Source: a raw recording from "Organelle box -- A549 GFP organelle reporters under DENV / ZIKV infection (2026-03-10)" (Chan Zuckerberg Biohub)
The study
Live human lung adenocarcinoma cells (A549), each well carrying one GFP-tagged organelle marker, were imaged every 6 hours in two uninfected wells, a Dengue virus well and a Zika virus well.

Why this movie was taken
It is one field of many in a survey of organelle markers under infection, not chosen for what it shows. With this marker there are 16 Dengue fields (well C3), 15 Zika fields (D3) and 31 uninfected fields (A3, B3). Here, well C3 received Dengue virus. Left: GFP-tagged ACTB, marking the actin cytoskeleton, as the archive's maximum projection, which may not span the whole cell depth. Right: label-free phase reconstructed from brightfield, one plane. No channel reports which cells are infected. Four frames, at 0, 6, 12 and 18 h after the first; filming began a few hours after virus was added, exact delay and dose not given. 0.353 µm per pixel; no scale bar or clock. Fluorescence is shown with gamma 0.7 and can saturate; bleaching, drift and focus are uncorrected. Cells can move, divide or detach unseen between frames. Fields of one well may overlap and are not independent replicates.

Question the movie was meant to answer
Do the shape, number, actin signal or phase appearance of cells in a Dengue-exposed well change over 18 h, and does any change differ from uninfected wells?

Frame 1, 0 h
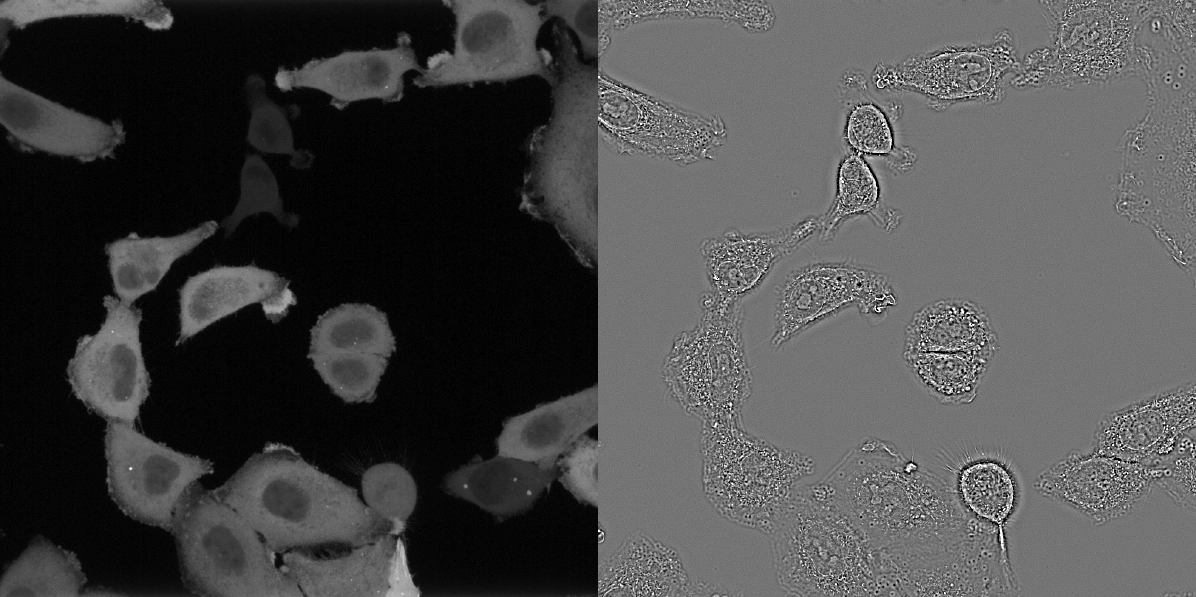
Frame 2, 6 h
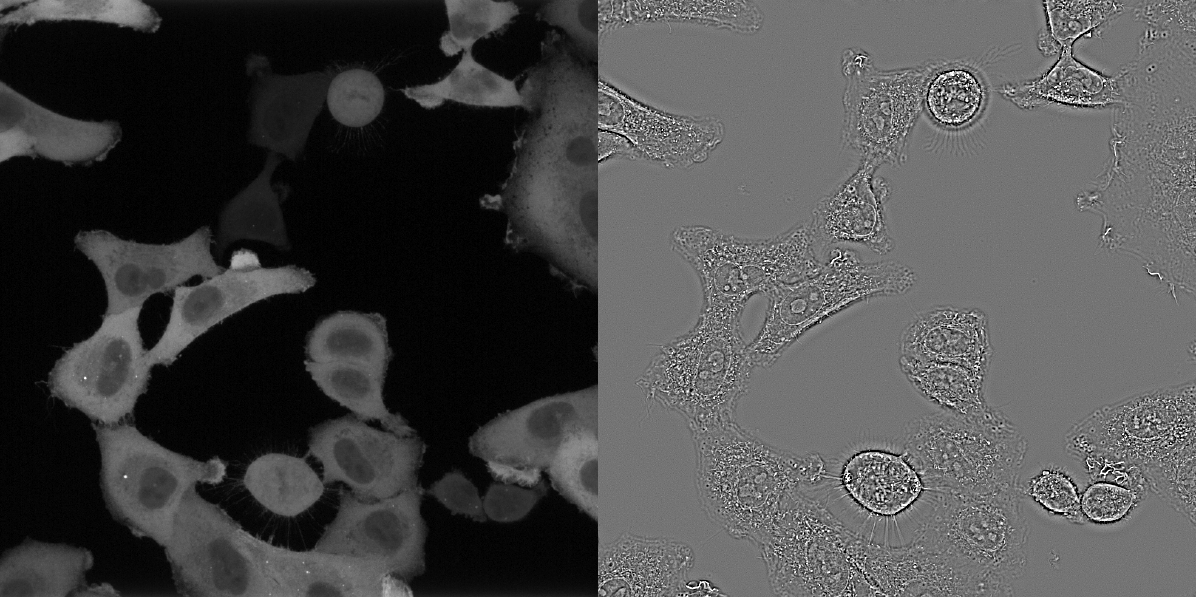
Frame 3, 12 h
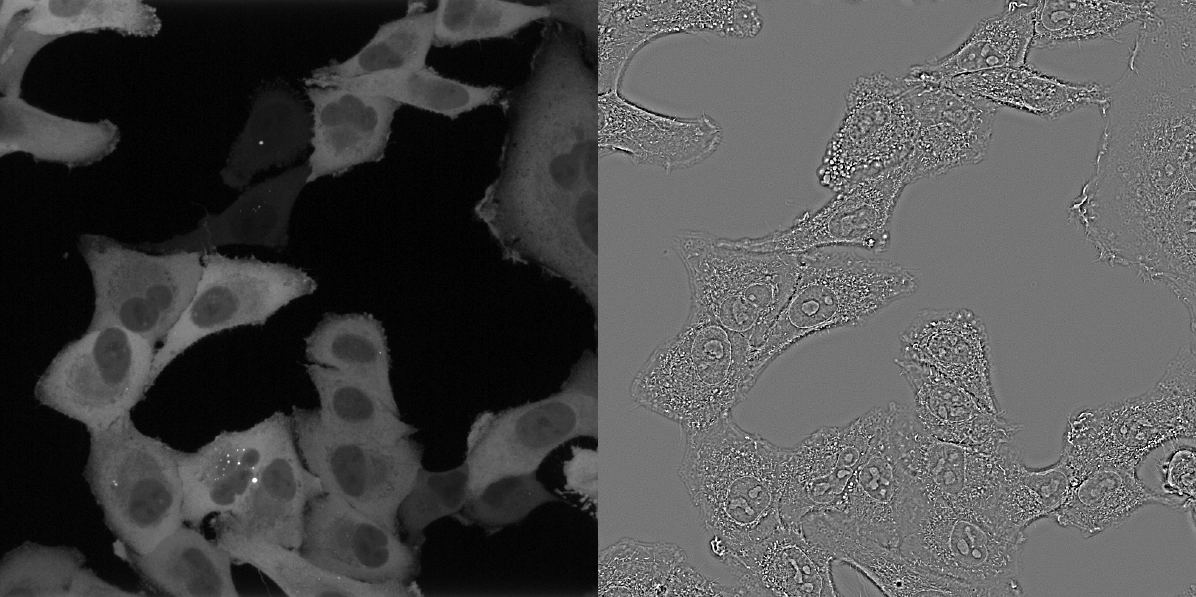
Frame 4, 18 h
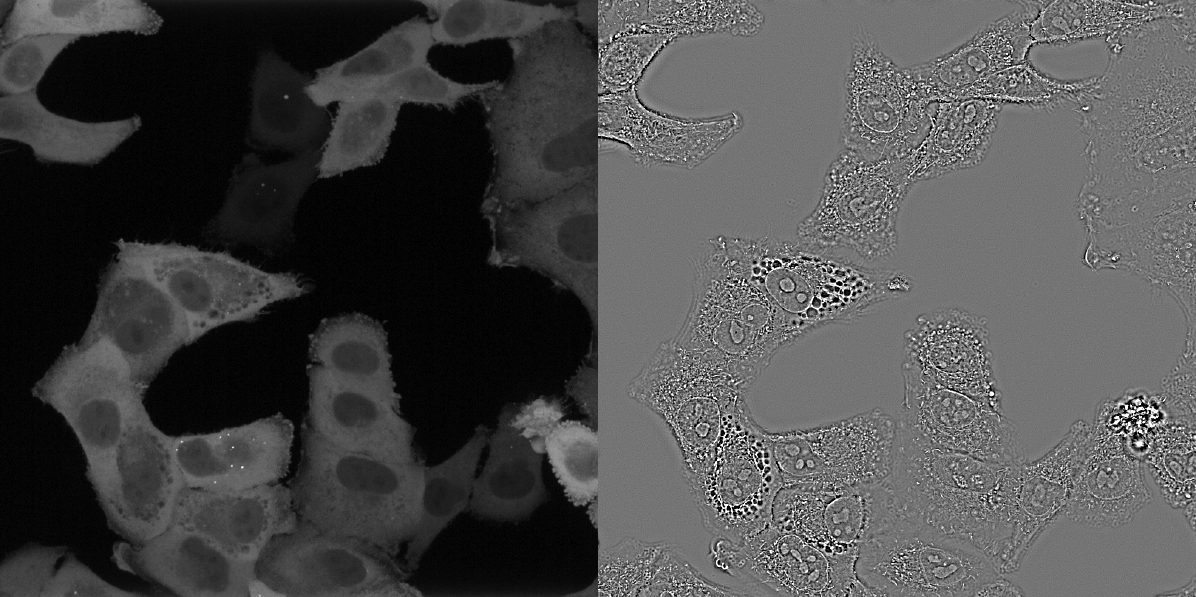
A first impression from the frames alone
Three attached cells fill with phase-dark, GFP-ACTB-poor vacuoles between 12 and 18 h while their neighbours stay clear. Seen: at 18 h, round bodies that are dark in phase crowd around the nuclei of three cells, and the larger ones displace GFP-ACTB. These bodies are not conspicuous at 12 h. The cells keep their attachment, nuclei and fine edge projections, and cells touching them in the same medium are largely clear. Established: viruses, lipid stress and blocked endolysosomal traffic can all vacuolate cells. Inference: the patchiness points to a per-cell trigger such as infection, cell state or uptake history, more than to a uniform medium effect. The contents look watery rather than lipid-rich, but one phase plane cannot settle that. Infected cells are not marked.

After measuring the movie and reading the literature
Three dengue-exposed cells fill with probable fluid vacuoles
In one field of human lung cells exposed to dengue virus, three of roughly 25 cells became packed around the nucleus with round, probably fluid-filled vacuoles between 12 and 18 hours of filming, but the few fields that could be compared do not show that the virus was the cause.

The tests that would tie this to Dengue could not be run: no channel marks infected cells, only six of 62 fields were seen, and scoring was unblinded. What follows is a confirmed change in three cells, with its cause open.

At 12 h three A549 cells looked like their neighbours. At 18 h their cytoplasm was packed around the nucleus with round, phase-dark bodies, median 1.7-2.1 µm across. That is 3 of roughly 25 cells in the field, counted by eye; the third is affected more weakly. All three stayed flat, with intact nuclei.

The change is large. Strongly dark area rose from 0.07-0.6% to 4-6% of each cell's box, while neighbour boxes stayed below 1% at 18 h. Background was constant. Fine detail rose slowly across the movie, so some focus change is possible, but filled and clear cells lie side by side. About 37-50% of the bodies have a GFP-ACTB dip, against 12-15% of random sites. A maximum projection would dilute such holes, not create them. The single phase plane could have missed earlier bodies at other depths.

The bodies are probably fluid-filled: dense nucleoli are bright here, so dark suggests low density. That is inference, and lipid would exclude GFP too.

Does it follow the virus? A second Dengue field has one clear similar cell at 18 h and one doubtful; a third has none. Two uninfected fields have no fully packed cell. Leaving out the field chosen for this feature, that is one clear cell in two Dengue fields against none in two uninfected fields, which does not distinguish them. Milder look-alikes also occur in uninfected cells and in Dengue cells at 0-6 h. Zika cells have looser vacuoles. Automated counts failed to separate wells: controls and Zika also scored, and a strict filter missed the second visible case. Phase-GFP correlation was present in clear cells too. I put a Dengue-linked trigger at about 40%. The first reader's per-cell trigger is reasonable; infection is untested.

The nearest paper I opened reports paraptosis-like vacuolization in Zika-infected human myoblasts (PMC7508361). Dengue vacuolation is reported in blood phagocytes and glioblastoma cells, and drug-treated A549 cells vacuolate without virus. The record has no paper. What is left as new is a 12-18 h window in a few live A549 cells. Blinded scoring of all 62 fields, then staining for viral antigen, LAMP1, an ER marker and neutral lipid, would settle cause and origin.

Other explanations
1. Vacuolation unrelated to the virus (cell state, macropinocytosis, reporter, light or medium stress), about 45%. For: uninfected cells hold small ring-like dark bodies, one compact uninfected1_8 cell at 0 h crowds them at one end, and one uninfected2_4 cell at 0 h has many perinuclear vesicles; DENV_8 has cells with crowded dark bodies at 0 and 6 h; drugs vacuolate A549 through macropinosomes (PMC9267113). Against: none of the 8 uninfected frames shows the fully packed GFP-poor form. Two fields cannot exclude a rate of a few percent.
2. Well effect in C3 (medium, dose, edge), about 15%. One well per virus cannot separate it from infection. Items 1, 2 and the Dengue-linked 40% share the trigger probability; items 3-5 concern what the bodies are.
3. Lipid droplets or other dense bodies seen out of focus, about 15%. For: one phase plane; lipid would also exclude GFP. Against: dark contrast beside sharply focused nuclei.
4. Surface blebs or dying cells, about 5%. Blebs in uninfected1_8 are bright, GFP-filled and projecting; these bodies are dark and inside flat cells.
5. Whole-frame focus, splice or display artefact, under 5%.

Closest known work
Nearest opened: PMC7508361 (passages read). Zika-infected human myoblasts show paraptosis-like vacuolization with ER changes by EM at 48 h. Same: flavivirus, cytoplasmic vacuoles. Differs: Zika, muscle cells, fixed, infected cultures with controls.
PMC5470047 (Monel 2017; tried, not in the open collection): massive vacuolization in Zika-infected cells, known here only through that citation.
PMC8121593 (passages read): Dengue in whole blood, vacuolated cells 82.5% against 24.1% in mock at 24 h. Differs: blood phagocytes, Giemsa.
PMC10476378 (passages read): one DENV3 isolate, vacuolized U251 glioblastoma cells and hypertrophic ER by EM.
PMC4018392 (abstract only): tick-borne encephalitis virus vacuolizes Caco-2 cells, with dilated rough ER.
PMC9267113 (opened, abstract and introduction passages): Jaspine B vacuolates A549 cells by methuosis, no virus.
PMC6249643 (abstract only): label-free holotomography of cytopathic effects of other viruses.
Left as new: only a 12-18 h window for individual live A549 cells in a Dengue well, by phase and GFP-ACTB, with infection unproven.

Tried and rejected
Dark-blob counts did not separate wells: Zika_14 at 18 h had 174 and the main movie 142; blebbing cells gave uninfected1_8 up to 46 clustered blobs.
Requiring a GFP dip left 48 clustered bodies in the main 18 h frame, but also 17 in ZIKV_14, 11 in DENV_8, 8 in DENV_14 and, in uninfected1_8, 11 at 0 h and 8 at 12 h. Crops show the uninfected cluster is a blebbing cell, so this measure is not clean either.
A strict roundness filter found clusters only in the main 18 h frame (9 bodies). It missed the visible DENV_8 cell at its cutoff (best 4 neighbours; ZIKV_14 3; controls at most 2), so its zeros elsewhere do not count as absence. It was chosen after seeing the case.
Phase-GFP correlation was unspecific.
Not done: per-cell segmentation, blinded scoring, significance test, measurement of GFP brightness against vacuolation. DENV_7, ZIKV_2, uninfected1_1 and uninfected2_15 were not opened (limit of five).

